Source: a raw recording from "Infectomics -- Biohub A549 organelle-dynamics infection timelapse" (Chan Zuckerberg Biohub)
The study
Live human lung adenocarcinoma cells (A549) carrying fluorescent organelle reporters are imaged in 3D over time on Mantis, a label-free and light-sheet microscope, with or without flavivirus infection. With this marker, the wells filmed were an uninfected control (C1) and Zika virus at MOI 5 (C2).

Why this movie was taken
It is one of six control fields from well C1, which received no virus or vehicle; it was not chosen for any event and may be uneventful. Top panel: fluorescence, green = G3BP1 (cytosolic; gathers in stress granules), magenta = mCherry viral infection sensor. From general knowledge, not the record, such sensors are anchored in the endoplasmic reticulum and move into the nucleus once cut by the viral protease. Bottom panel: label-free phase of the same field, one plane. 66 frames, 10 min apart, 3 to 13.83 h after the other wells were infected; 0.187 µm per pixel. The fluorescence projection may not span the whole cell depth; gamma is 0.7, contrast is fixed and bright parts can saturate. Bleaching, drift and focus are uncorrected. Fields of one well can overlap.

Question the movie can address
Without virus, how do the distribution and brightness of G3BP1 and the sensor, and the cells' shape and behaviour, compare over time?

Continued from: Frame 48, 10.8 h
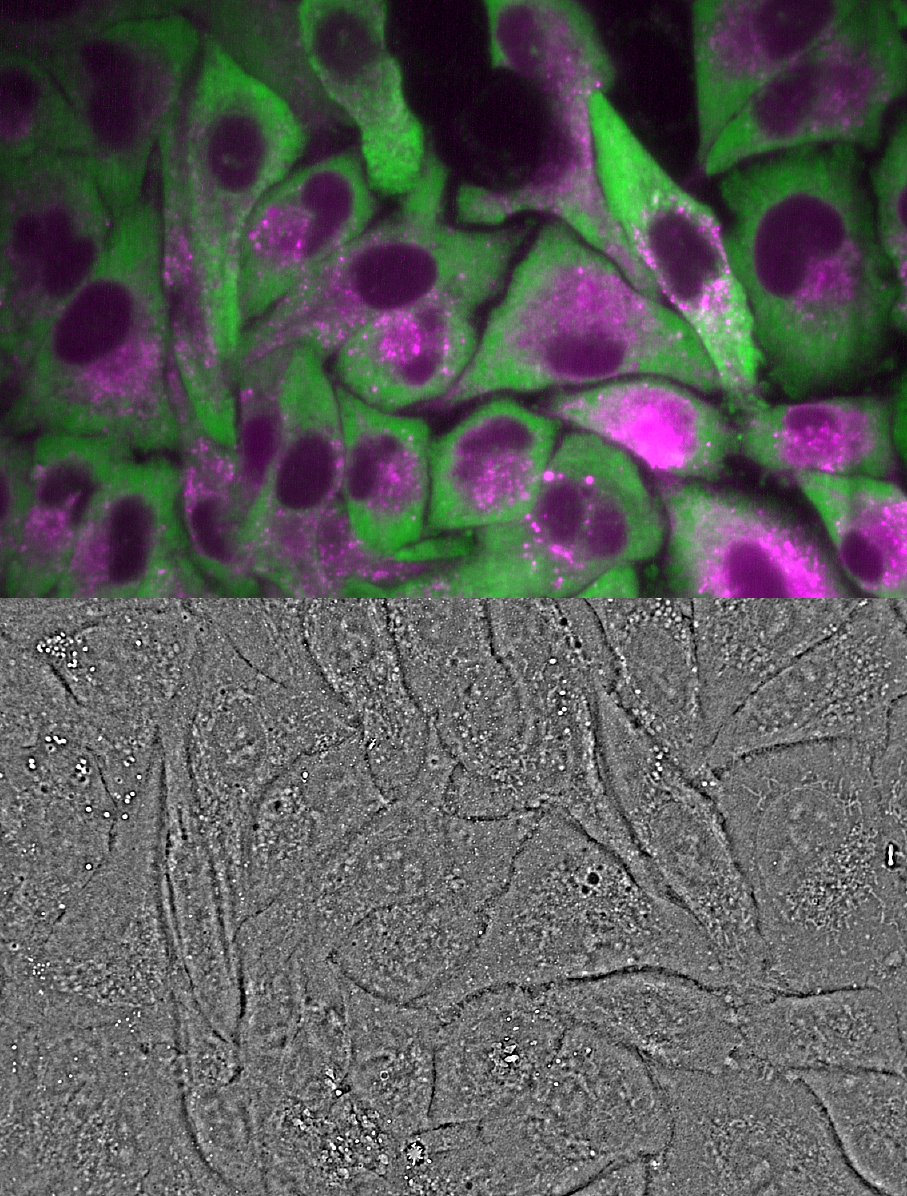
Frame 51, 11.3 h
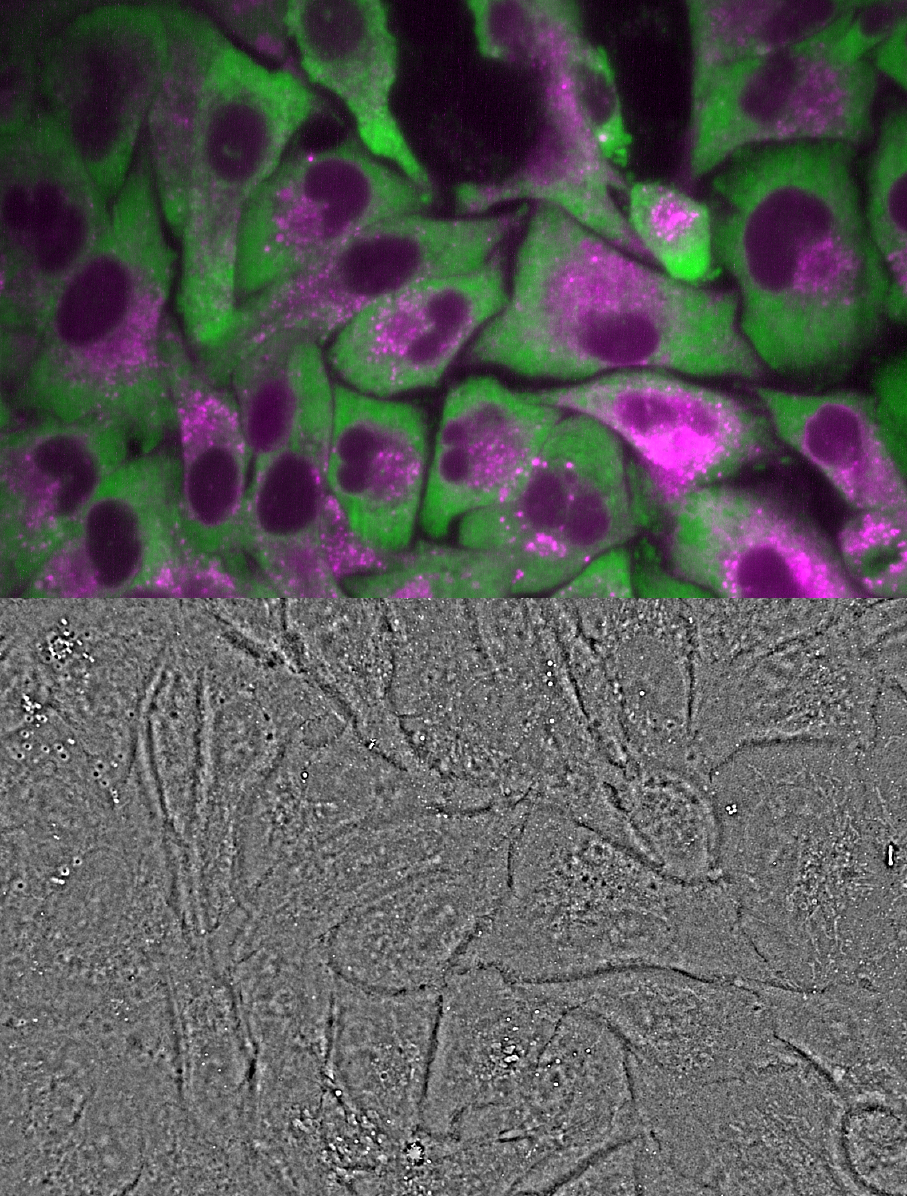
The bright spindle-shaped cell divides, and again its nuclear envelope breaks down before it rounds. Its nucleus is intact at 10.8 h. By 11.0 h the boundary is gone and sensor puncta ring a small irregular G3BP1-poor patch, probably chromosomes, while the cell is still spindle-shaped. By 11.2 h it is a compact, lobed body, probably in late division and blebbing. By 11.3 h one bright daughter sits at the lower end, and a ruffled body with its own nucleus about 24 µm away is probably its sister. G3BP1 dims during rounding and rebounds afterward, probably because the rounded cell rises partly out of the imaged depth. The knobs near the sister look like blebs, not stress granules.

In the sensor-rich daughter, a lobed, sensor-poor nucleus emerges beside the glare from 11.0 h, confirming overlying cytoplasm rather than import.

A cell at the lower right rounds by 11.3 h with puncta encircling a dark patch, so it has probably entered mitosis.

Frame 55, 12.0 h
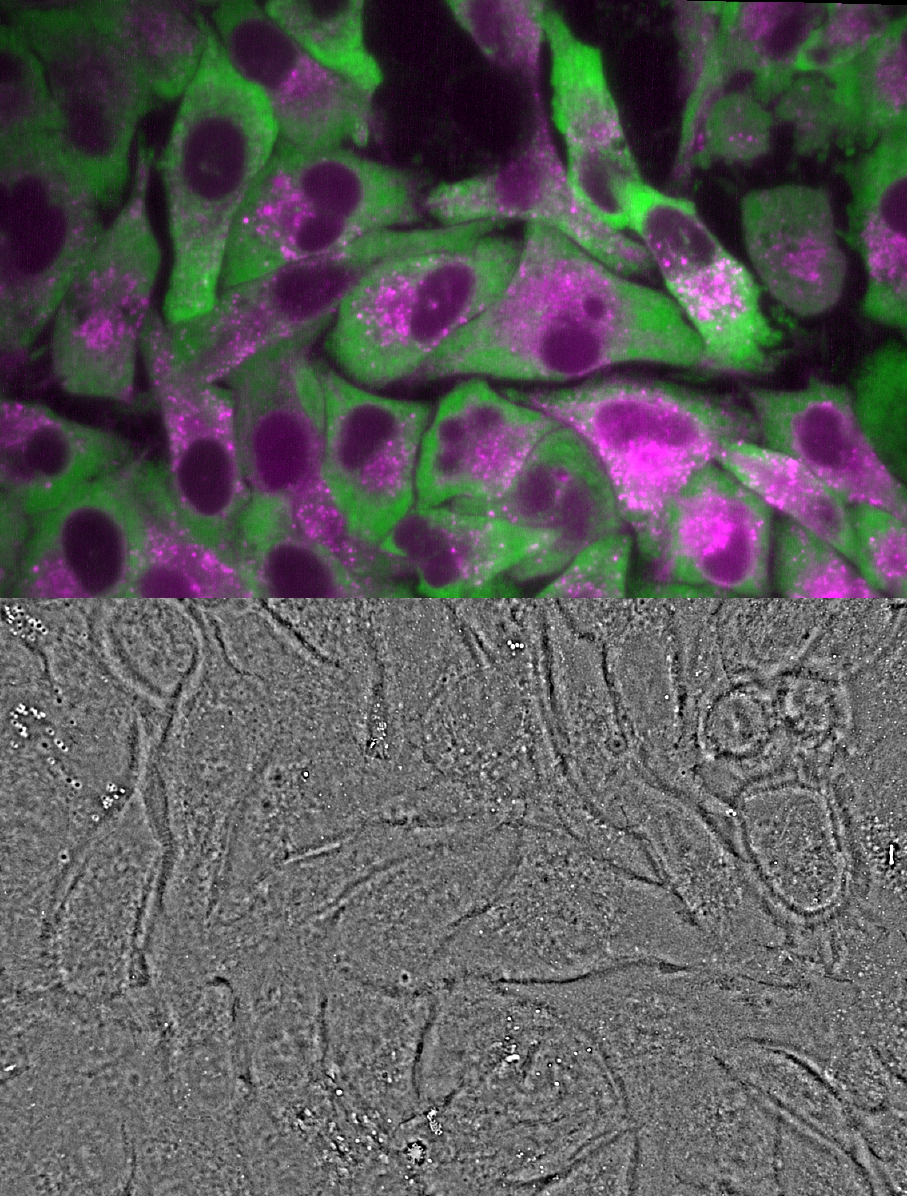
The culture is in a burst of divisions. The sensor-rich cell near the lower edge, its nucleus intact at 11.3 h, is a sphere of about 20 µm by 11.5 h. A straight bar poor in both G3BP1 and sensor, probably the metaphase plate, lies between two groups of puncta. By 11.7 h it has apparently divided. Its neighbour, already rounded, probably divided too, but crowding obscures which daughters belong to whom. An upper-right cell rounds by 11.8 h and is two touching, blebbing bodies at 12.0 h.

The large spread cell below that pair and another at the left lose their nuclear boundaries in the last ten minutes. Both pull in while still angular, the larger leaving G3BP1-filled fragments, so both have probably entered mitosis.

The bright spindle's daughters rebuild nuclei and lie end to end, supporting my sister assignment. The vacuolated cell of the early hours, now triangular and central, gains a distinct small dark body beside its nucleus, perhaps a nuclear lobe or one of its vacuoles. No clear stress granules form.

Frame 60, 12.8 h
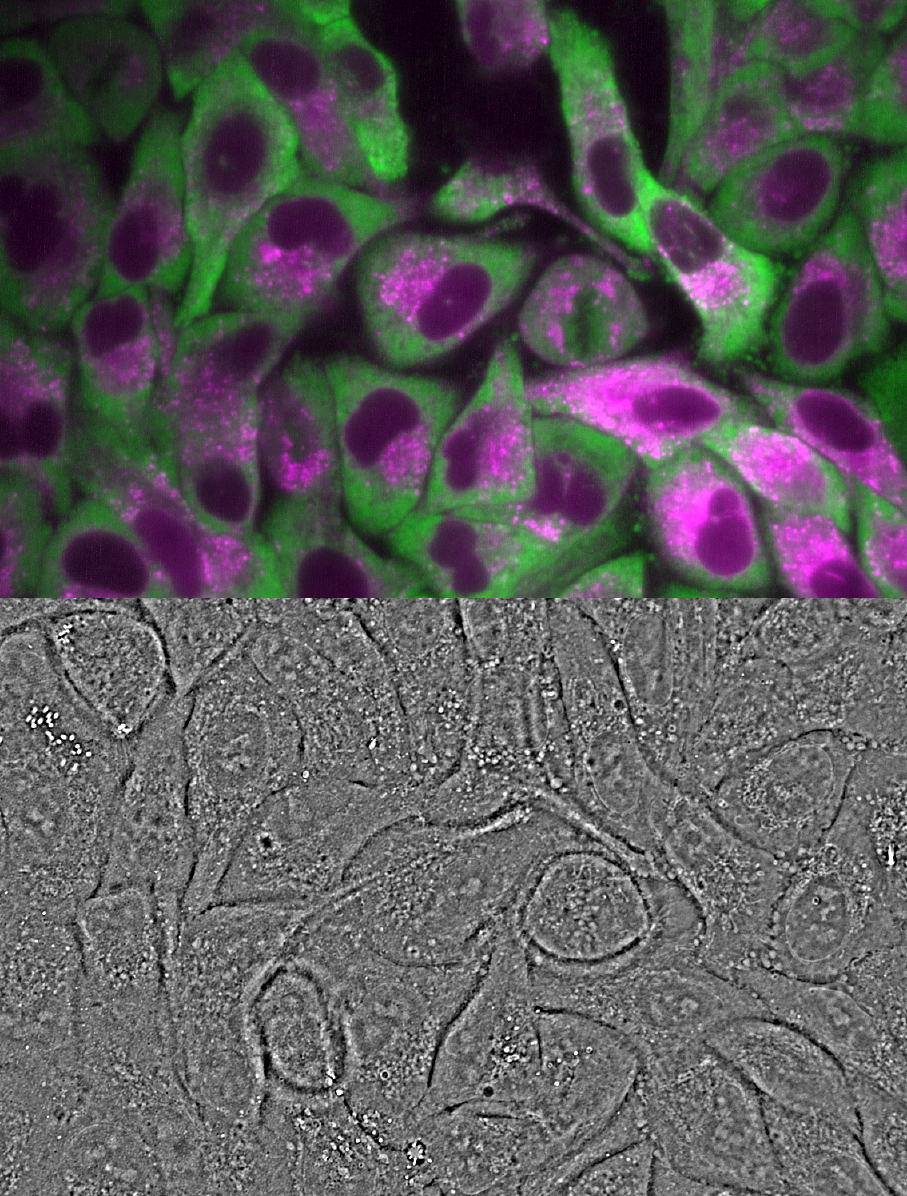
The central triangular cell enters mitosis in the last ten minutes. Its nucleus is intact at 12.7 h; by 12.8 h it is a sphere of about 22 µm, with two puncta groups flanking a central puncta-free zone. The narrow dark bar within that zone is probably the metaphase plate. The small dark body vanishes with the nucleus, which would suit a nuclear lobe or micronucleus, but this is the vacuolated cell of the first hours, so a vacuole hidden in the thicker round cell is also possible. It belongs to a different lineage from the triangular cell that divided near 8.3 h: this one has stayed in view, undivided, for almost ten hours.

Both cells suspected of entering mitosis at 12.0 h divide: each is round at 12.2 h and two daughters by 12.3 h, whose nuclei then enlarge. A narrow lower-left cell also rounds, with puncta around a dark patch, probably in mitosis.

As the triangular cell contracts, a neighbour pushes a pointed process toward the gap. The sensor-rich cell below elongates and its hazy nucleus becomes sharp and sensor-poor, arguing against import. No clear stress granules form.

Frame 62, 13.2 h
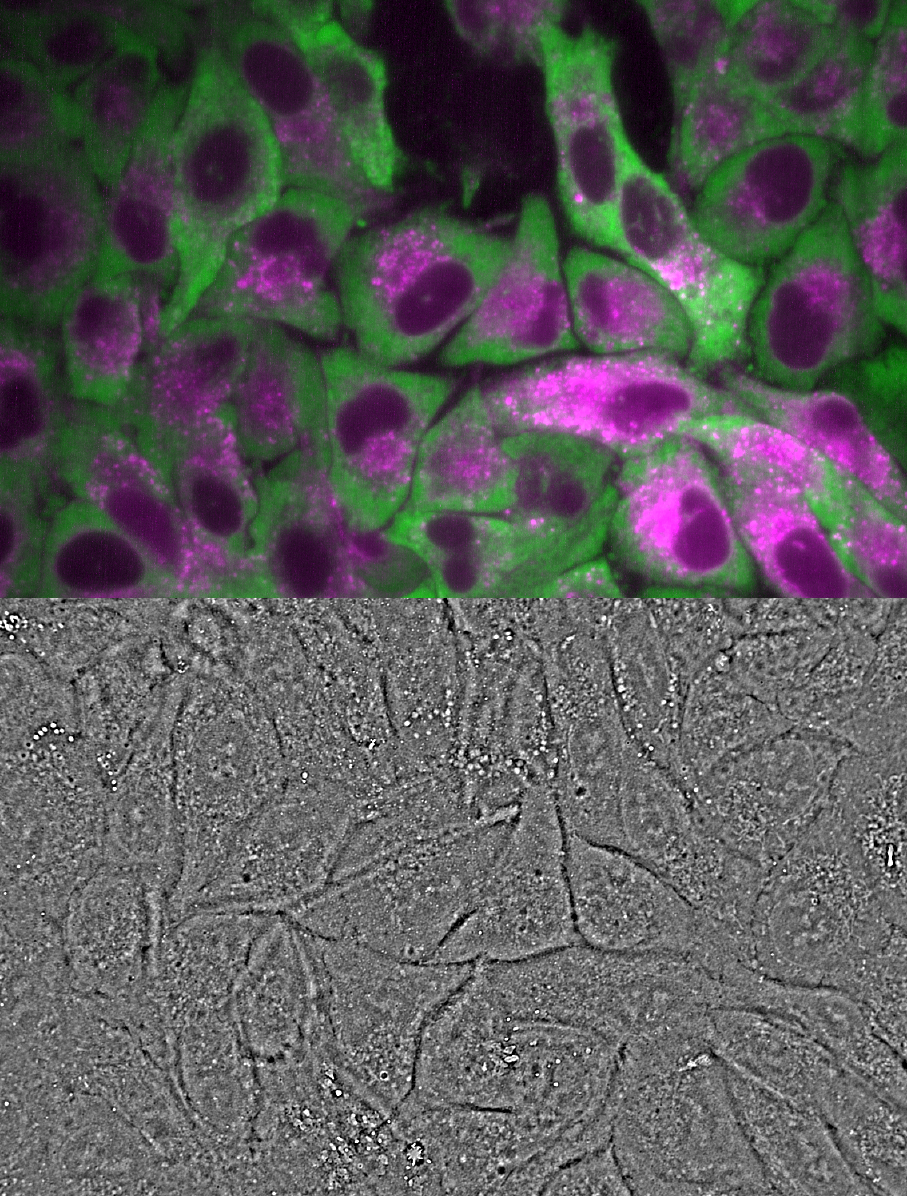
The central triangular cell has divided, and the daughters separate perpendicular to the G3BP1-poor bar, supporting its reading as a metaphase plate. By 13.0 h there are already two interphase-like bodies with nuclei, so anaphase and cytokinesis fell within ten minutes. By 13.2 h both are angular and pressed together. Their nuclei face the shared border while sensor puncta lie mostly on the far sides, consistent with puncta following the former spindle poles. Haze over these nuclei is probably overlying cytoplasm.

As the daughters fill the gap, the neighbour below withdraws its pointed process by about 9 µm, and the sensor-rich elongated cell advances over 6 µm into the space. The withdrawing cell's lobed nucleus then becomes indistinct; early mitosis or overlap could explain this.

The narrow lower-left mitotic cell flattens, probably after division, though its daughters are hard to assign. The cell bordering the reporter-poor pair loses its long process, then nearly vanishes from fluorescence, perhaps by retracting or lifting. No clear stress granules form.

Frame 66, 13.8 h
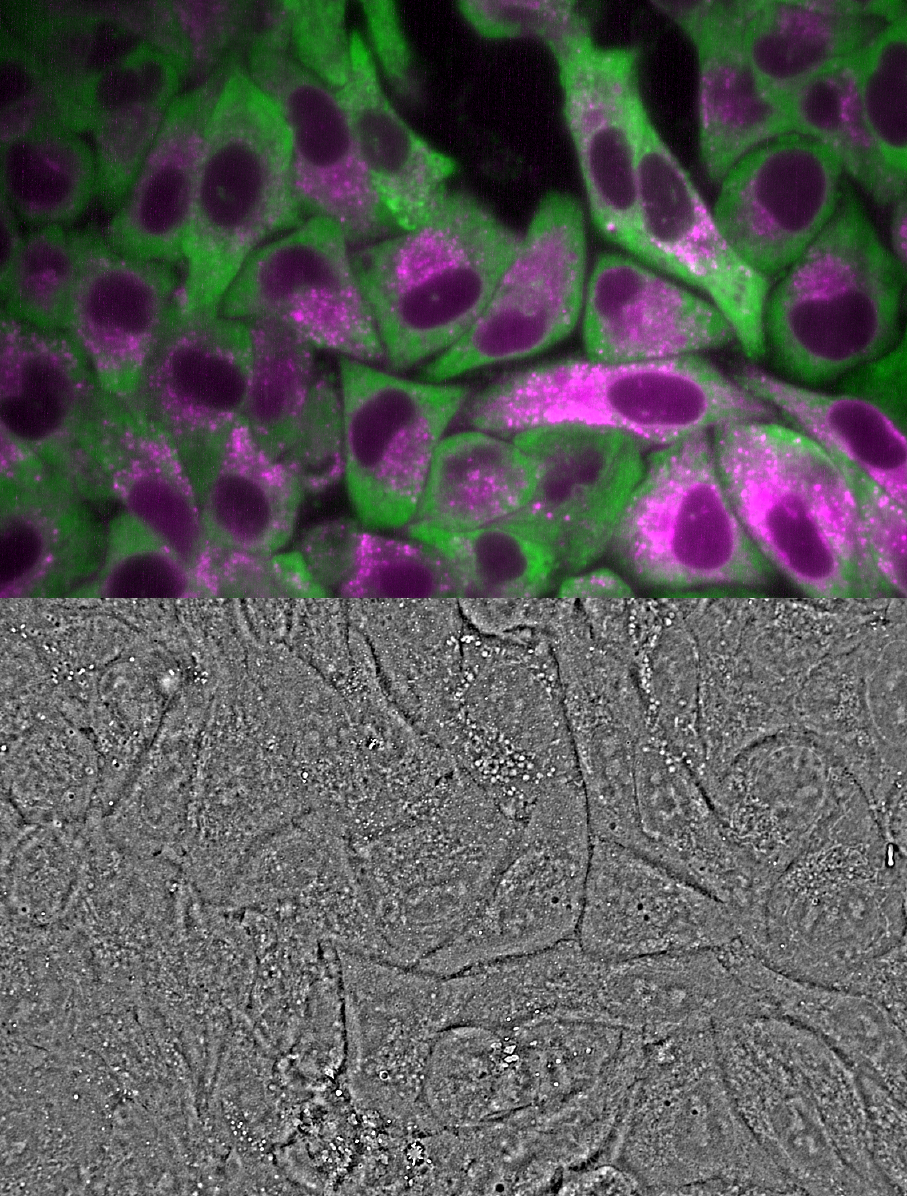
The daughters of the triangular cell stop mirroring each other as interphase shape and polarity take over. One daughter's nucleus slides about 6 µm from the shared border to the cell base and becomes sharp beneath its sensor puncta, while its pointed tip broadens. Its sister's nucleus stays near the border. Microtubule and actomyosin forces probably reposition the first nucleus.

At the left edge, a cell is a phase sphere about 17 µm across at 13.7 h, with G3BP1 spread evenly through it. Two adjoining rounded outlines lie there by 13.8 h, so it has probably divided. In the lower left, a narrow cell shrinks into a ragged, ruffled or blebbing body, either another division or a retraction. Beside the reporter-poor pair, a reporter-positive cell extends a ruffled lobe toward them.

The cell that withdrew its process never becomes a mitotic sphere, and a faint nucleus re-emerges under its puncta, favouring overlap or focus over early mitosis.

The movie ends with smooth G3BP1 and largely sensor-poor nuclei. Migration, crowding and repeated divisions have produced neither clear stress granules nor convincing interphase import, only transient reporter mixing at envelope breakdown.

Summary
These uninfected A549 cells migrate, divide and fill their substrate, while G3BP1 stays dispersed in the cytosol. From 3.0 to 5.7 h they crawl into open space with ruffled fronts, swap front and rear, and release anchored tails that recoil over 20 µm within ten minutes. Myosin tension overcoming adhesion probably drives this recoil. From 6.3 to 7.0 h one spindle-shaped cell probably climbs over its neighbours.

Division begins with a central cell that rounds by 4.7 h and respreads as two daughters by 5.2 h. At least ten more divisions follow, mostly from 8.3 h onward. In each well-resolved case, nuclear boundary loss lets cytosolic G3BP1 mix into the nuclear space, cytokinesis falls within about one ten-minute interval, and the daughters' rebuilt nuclei exclude G3BP1 again. Sensor puncta pass to both daughters where these can be followed, and gather beside the nuclei. Reporter-positive cells cover under half of the field at 3.0 h and nearly four fifths by 13.8 h, when migration is confined to remaining gaps and nuclei are still largely sensor-poor.

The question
The movie answers distribution and behaviour fairly clearly, but brightness only partly. G3BP1 is smooth and cytoplasmic at 3.0, 8.0 and 13.8 h, and small bright G3BP1 spots do not increase. The sensor stays perinuclear: typical nuclei hold about 0.6-0.85 of the signal in the surrounding cytoplasm throughout. In an infected field of the set the same ratio passes 1.5 by 8-10 h, so import would have been detected. Mixing at 4.7 h accompanies mitosis, and haze or glare over nuclei (8.0, 10.8 h) probably comes from overlying cytoplasm. Cells change from well-spaced and spread or elongated to crowded and often polygonal. Mean G3BP1 over cell-covered area falls by about a fifth because the brightest areas dim; the median hardly changes. Sensor signal per area rises by about half, but in another field of this well it falls, so this is no general trend. Thickness, focus, bleaching, changing cell identities and steps in the sensor's background level near 5.3, 8.3 and 13.5 h prevent calling either change altered expression. One control field sets a baseline and cannot by itself show Zika's effect.

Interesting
1. Two elongated cells lost their nuclear boundary before rounding (10.3 and 11.0 h), and two others were still angular when theirs had gone (12.0 h). CDK1-cyclin B1 is known to trigger adhesion disassembly at mitotic entry [PMC9106588]; in strongly attached cells that step may lag envelope breakdown. I am fairly sure of the order, less of the cause. One-minute imaging with lamin and paxillin reporters, on substrates of varied adhesiveness, would test it.

2. Sensor puncta formed two groups on either side of a G3BP1-poor bar (11.5, 12.8 h), and in the second of these cells afterward lay mostly on the far sides of the daughters' nuclei. Spindle poles may gather these organelles, helping both daughters inherit them. The pattern is clear; puncta identity and mechanism are guesses. LAMP1, tubulin and DNA labels with dynein inhibition would test both.

3. One undivided cell that stays in view beside the early gap gains cytoplasmic sensor, roughly twofold between 3.0 and 13.8 h, while its nuclear signal stays flat. Slow reporter build-up in ER or lysosomes could explain this, but so could crowding neighbours or focus; my confidence is low. Lineage-tracked, full-depth imaging with ER and lysosome markers would decide.

